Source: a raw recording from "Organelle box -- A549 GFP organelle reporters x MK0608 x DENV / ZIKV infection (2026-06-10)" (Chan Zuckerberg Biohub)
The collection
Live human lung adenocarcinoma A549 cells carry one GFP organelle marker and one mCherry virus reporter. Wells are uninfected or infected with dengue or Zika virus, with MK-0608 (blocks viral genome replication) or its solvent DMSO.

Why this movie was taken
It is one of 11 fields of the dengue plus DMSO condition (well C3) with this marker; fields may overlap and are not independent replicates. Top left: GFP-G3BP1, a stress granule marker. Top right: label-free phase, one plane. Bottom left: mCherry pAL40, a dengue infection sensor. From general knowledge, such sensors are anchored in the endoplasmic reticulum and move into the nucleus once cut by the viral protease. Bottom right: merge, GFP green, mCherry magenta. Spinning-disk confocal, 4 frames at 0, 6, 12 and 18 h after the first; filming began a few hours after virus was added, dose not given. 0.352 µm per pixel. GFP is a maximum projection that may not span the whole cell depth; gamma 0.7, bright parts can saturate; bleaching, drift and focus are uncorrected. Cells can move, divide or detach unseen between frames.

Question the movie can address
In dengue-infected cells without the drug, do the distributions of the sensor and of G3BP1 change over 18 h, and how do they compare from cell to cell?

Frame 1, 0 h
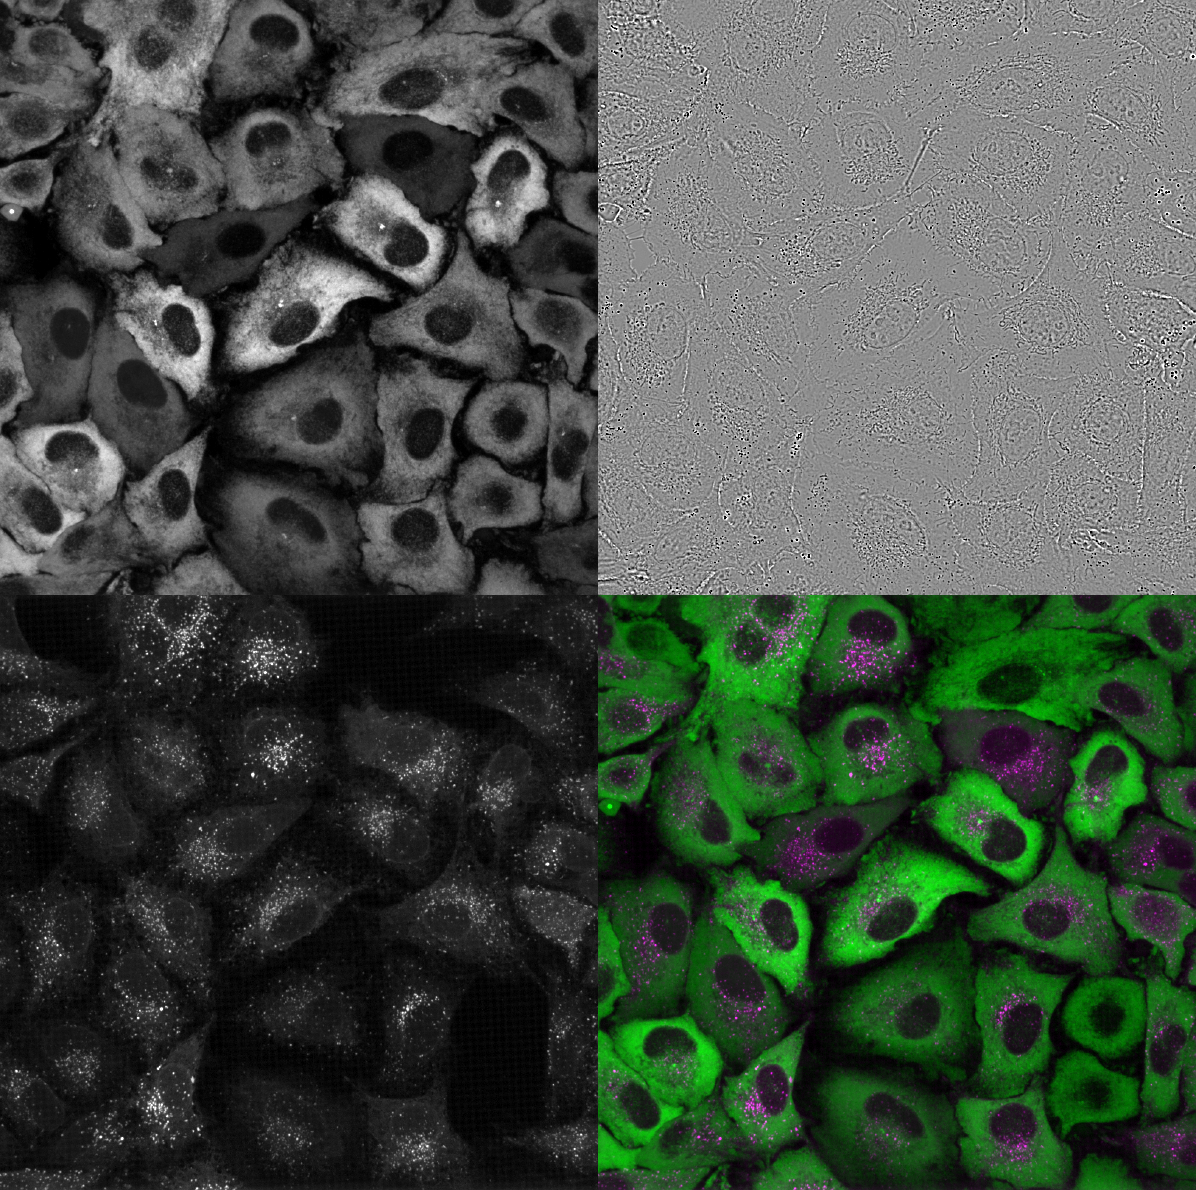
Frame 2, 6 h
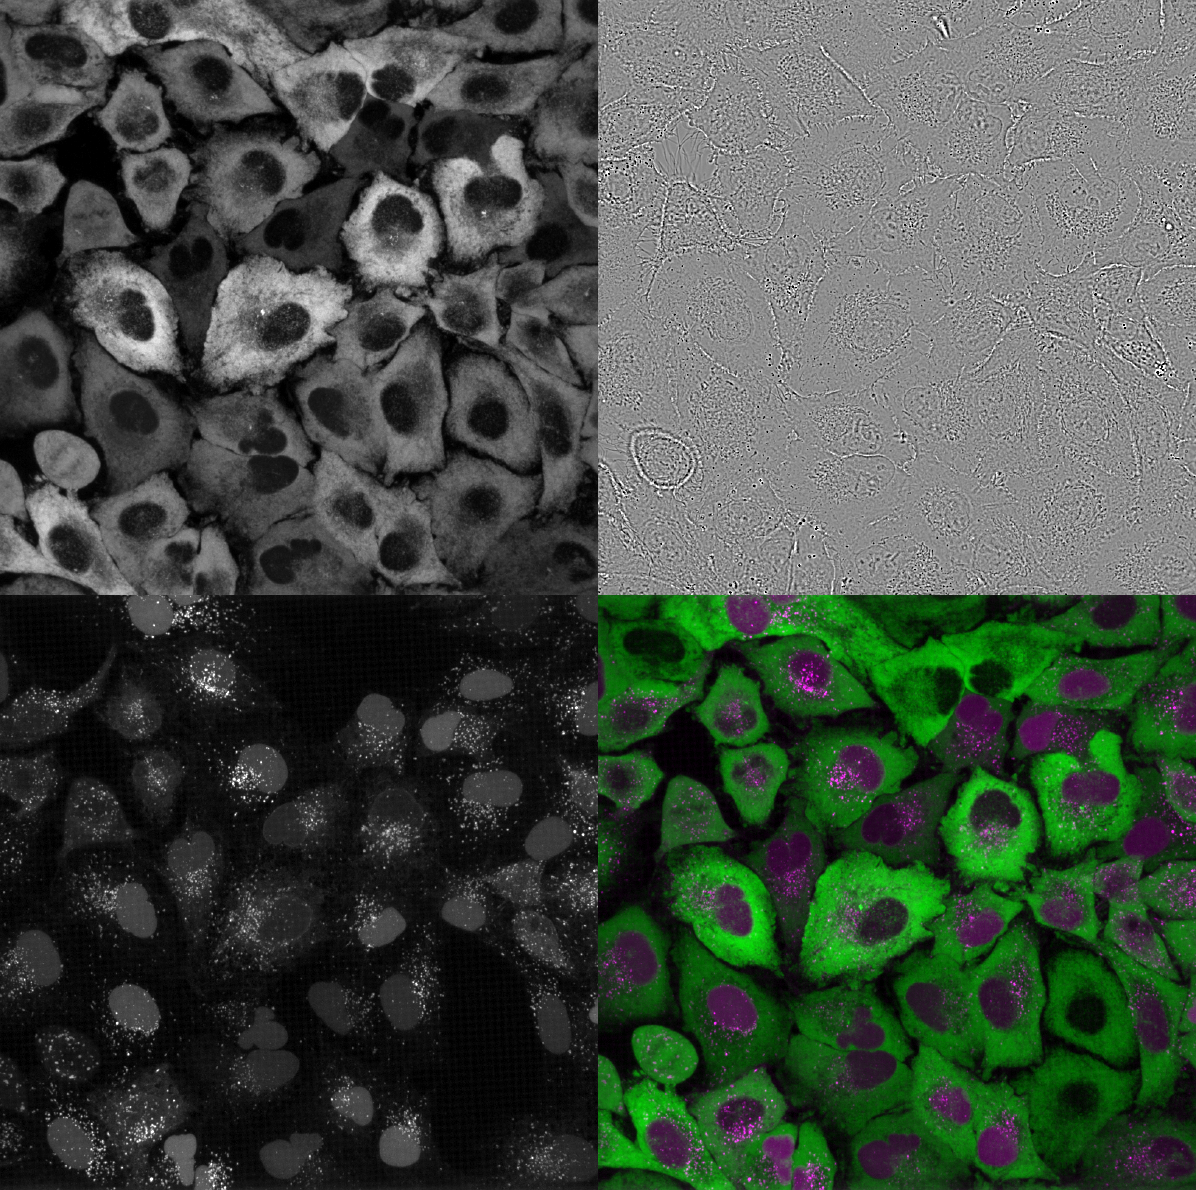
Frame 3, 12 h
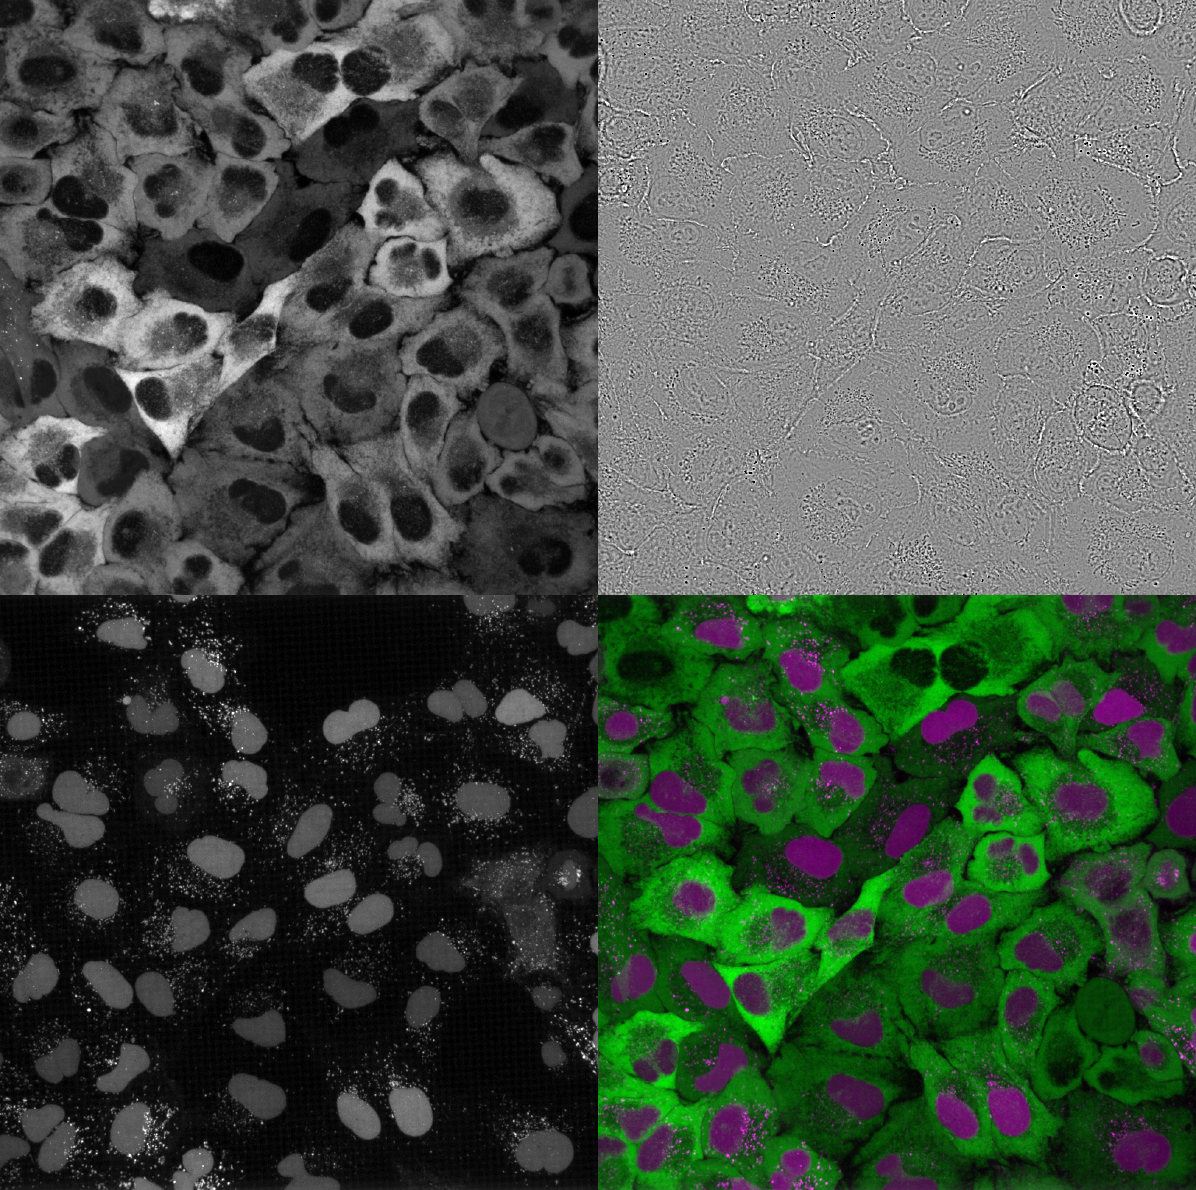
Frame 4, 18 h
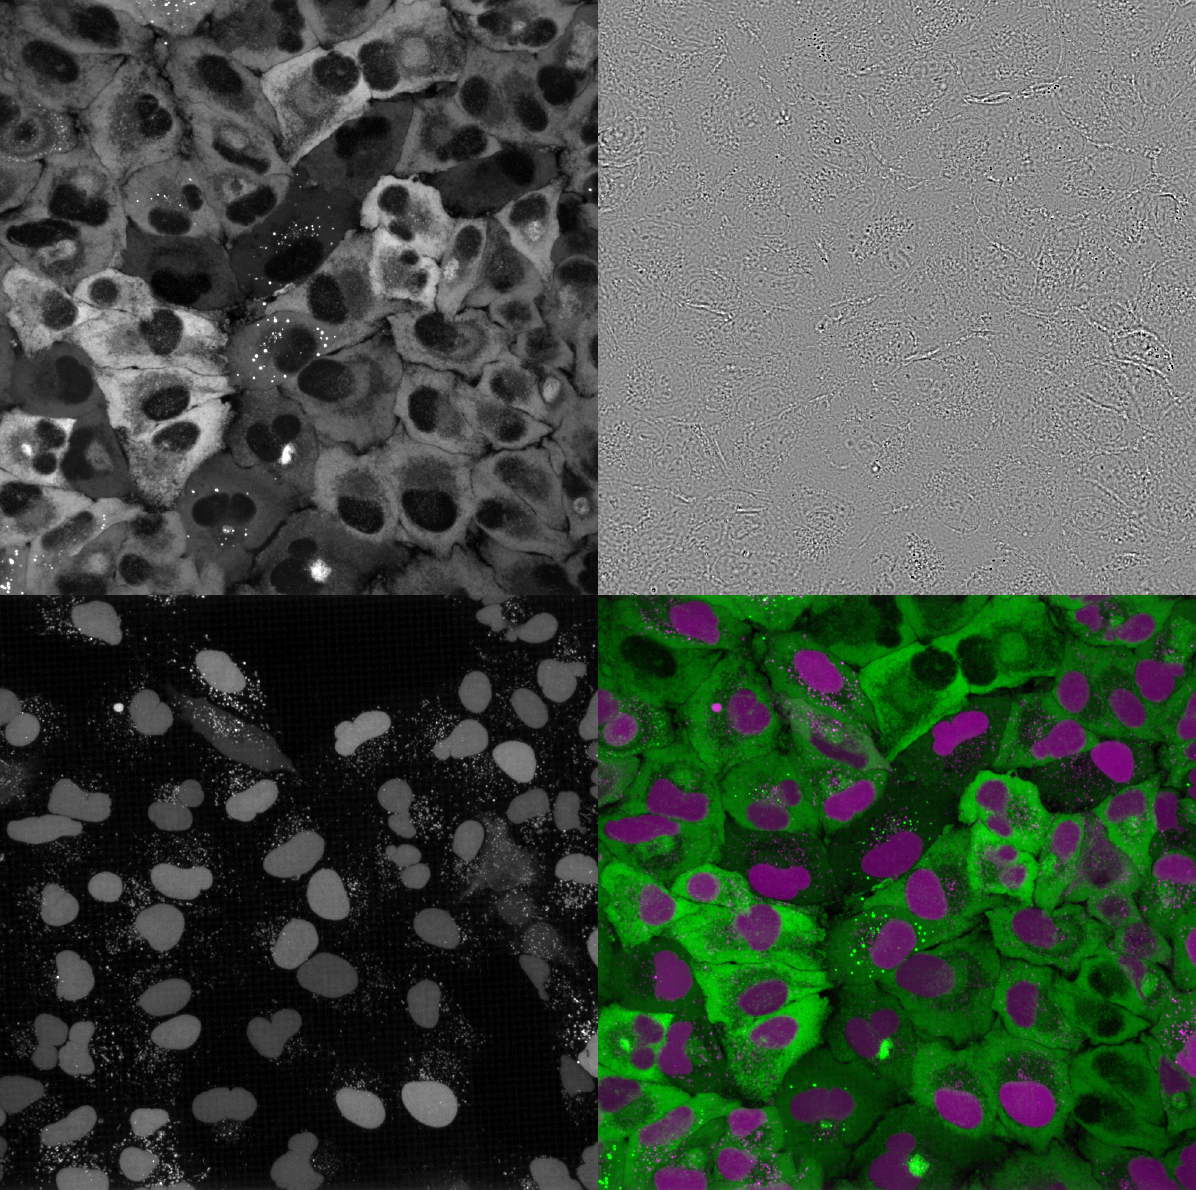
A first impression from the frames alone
G3BP1 forms a patch or ring inside the perinuclear zone that normally excludes it. At 12 h the zone beside the nucleus is dim and grainy. At 18 h several cells hold an oval patch or ring of G3BP1 within that zone, brighter than the zone but far dimmer than the foci and compact masses. The shape suggests cytosol or G3BP1 enclosed by a shell of excluding membrane. It is known that dengue replication membranes gather beside the nucleus. My inference is that G3BP1 either enters or binds a mature viral compartment, or fills a cytosolic pocket at the centrosome surrounded by expanded ER. Uninfected fields show such patches only rarely and faintly, which favours a link to infection, but one lies in a sensor-poor cell. This would be a G3BP1 location distinct from stress granules.

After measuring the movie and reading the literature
G3BP1 patch appears beside nucleus, dengue well
In one dengue-exposed well, 8 of 36 sampled cells in one field and 2 of 35 in another had, 18 hours into filming, an oval or ring of the stress-granule protein G3BP1 inside the zone beside the nucleus that is otherwise poor in it, while none of 144 sampled control cells did; what structure this is was not tested.

What is missing comes first. No membrane, centrosome or viral RNA was imaged, only projections were available, and all untreated dengue fields come from one well. Cause and compartment identity are therefore untested.

Beside the nucleus lies a zone poor in G3BP1. At 12 h it is dim and grainy; at 18 h I listed 18 patches or rings inside it in the main field. In shuffled crops I scored 8/36 cells there at 18 h, 0/72 earlier, 2/35 in a second dengue field, and 0/144 in uninfected and drug-treated dengue fields. Blinding was imperfect, and the two dengue fields differ. Sized patches are 6-10 µm. Nine cells followed by position gained enclosure between 12 and 18 h, though they were chosen for having a patch at 18 h. One cell in the second field had a patch already at 12 h.

About half the patches match cytosol of the same cell; 4 of 11 exceed its brightest sampled point, and one is clearly dimmer. A passive pocket explains the first group; the four suggest local concentration, with few reference points each. The median 2.45-fold contrast over the dim zone is biased upward by hand selection and by taking minima.

The drug-treated field I viewed also has nuclear sensor, unlike the uninfected one. Sensor release alone therefore does not give the patch. This fits a need for genome replication but does not show it.

The best reading is the hollow core of a viral membrane compartment. Zika and dengue-2 build toroidal compartments beside bean-shaped nuclei, with centrosome and microtubules in the Zika core. Against it, dengue toroids there matured at 48 h, not all strains form them, two listed patches lie in sensor-free cells, and 61/71 sampled dengue cells had no definite patch.

Direct recruitment to replication membranes is the main rival, since G3BP1 co-localises with Zika dsRNA and dengue 3'UTR RNA; but the surrounding zone stays dim. Aggresome-like deposits may explain the compact masses. A maximum projection could lay cytosol over the zone and mimic enclosure; controls processed alike do not show it, but z planes are needed. Denser controls were not matched, although the main field's own earlier frames, with few cells, had none.

The observation is confirmed in one well; its link to infection is supported, its meaning open. New in print, as far as a limited search shows, is the live appearance of this G3BP1 patch in dengue-exposed cells. SEC61B movies and single z planes are the next test.

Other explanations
1. G3BP1 recruited to viral replication membranes themselves, about 18%. For: co-localises with Zika dsRNA and co-sediments with replication membranes; 4 of 11 patches exceed sampled cytosol. Against: the surrounding zone stays dim; about half the patches only equal cytosol.
2. Juxtanuclear stress-granule cluster or aggresome-like deposit of the tagged protein, about 12%; likelier for compact masses and textured bright patches. For: compact masses share the site, and uninfected cells have small puncta there. Against: smooth texture and cytosol-like brightness of many patches.
3. Projection or focus, about 8%. A maximum projection can lay cytosol above or below the organelle zone over it and mimic an enclosed patch; more planes also raise a maximum. Against: absent in controls processed alike, sharp outlines. Only z planes would settle it.
4. Ordinary Golgi/centrosome or cell-shape effect, about 7%. Controls were denser (43-52 v 35-41 detected nuclei at 18 h) and not matched. Against: 0/72 in the main field at earlier times, when detected nuclei were as few or fewer at 0 and 6 h (30 and 38).
5. Well-specific stress, cutting across the above: not excluded, one well per arm. The MK-0608 field also has nuclear sensor, so sensor release alone is not enough, but this does not prove dependence on genome replication.

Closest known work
Nearest: PMC8699624 (passages read): Zika, and dengue-2 at 48 h, form toroidal perinuclear viroplasms beside concave nuclei; centrosome, microtubules and Golgi in the Zika core. Same: position, shape, nuclear bay. Differs: other cell line; the passages returned do not mention G3BP1.
PMC6613768 (passages read): G3BP1 co-localises with dsRNA and partly NS5 and co-sediments with replication membranes. Differs: Zika, Huh7, fixed cells; no enclosed core or timing in the passages.
PMC4081823 (passages read): dengue-2 3'UTR RNA co-localises with G3BP1 in puncta. Differs: puncta, not a large patch or ring.
PMC10754076 (passages read): live imaging of flavivirus ER clusters converging beside the nucleus; dengue too. No G3BP passage returned.
PMC13517270 (passages read): hollow core needs the centrosome; only MR766 Zika consistently gave discrete toroids. No G3BP passage returned.
PMC12282152 (abstract only): an arterivirus recruits G3BP1 to replication sites.
Left as new: the appearance over time, in live dengue-exposed cells, of a 6-10 µm G3BP1 patch or ring inside the G3BP1-poor zone. The search was limited.

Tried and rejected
An h-dome detector failed: 130 candidates, mostly cell edges, missing most obvious patches and giving similar counts in all conditions; it cannot count for or against. Single peripheral reference points were unreliable (patch 18's lay in a gap, patch 1's varied widely) and were replaced. A thresholded sensor-area measure did not separate infected from uninfected fields, so nuclear sensor was judged by view and not counted per cell. The nucleus finder missed or merged cells and picked some gaps, so the rates are sample rates. Dropped from my first draft: 'first surrounds, then fills' (never observed), 'replication-dependent', and the masses as a later stage.

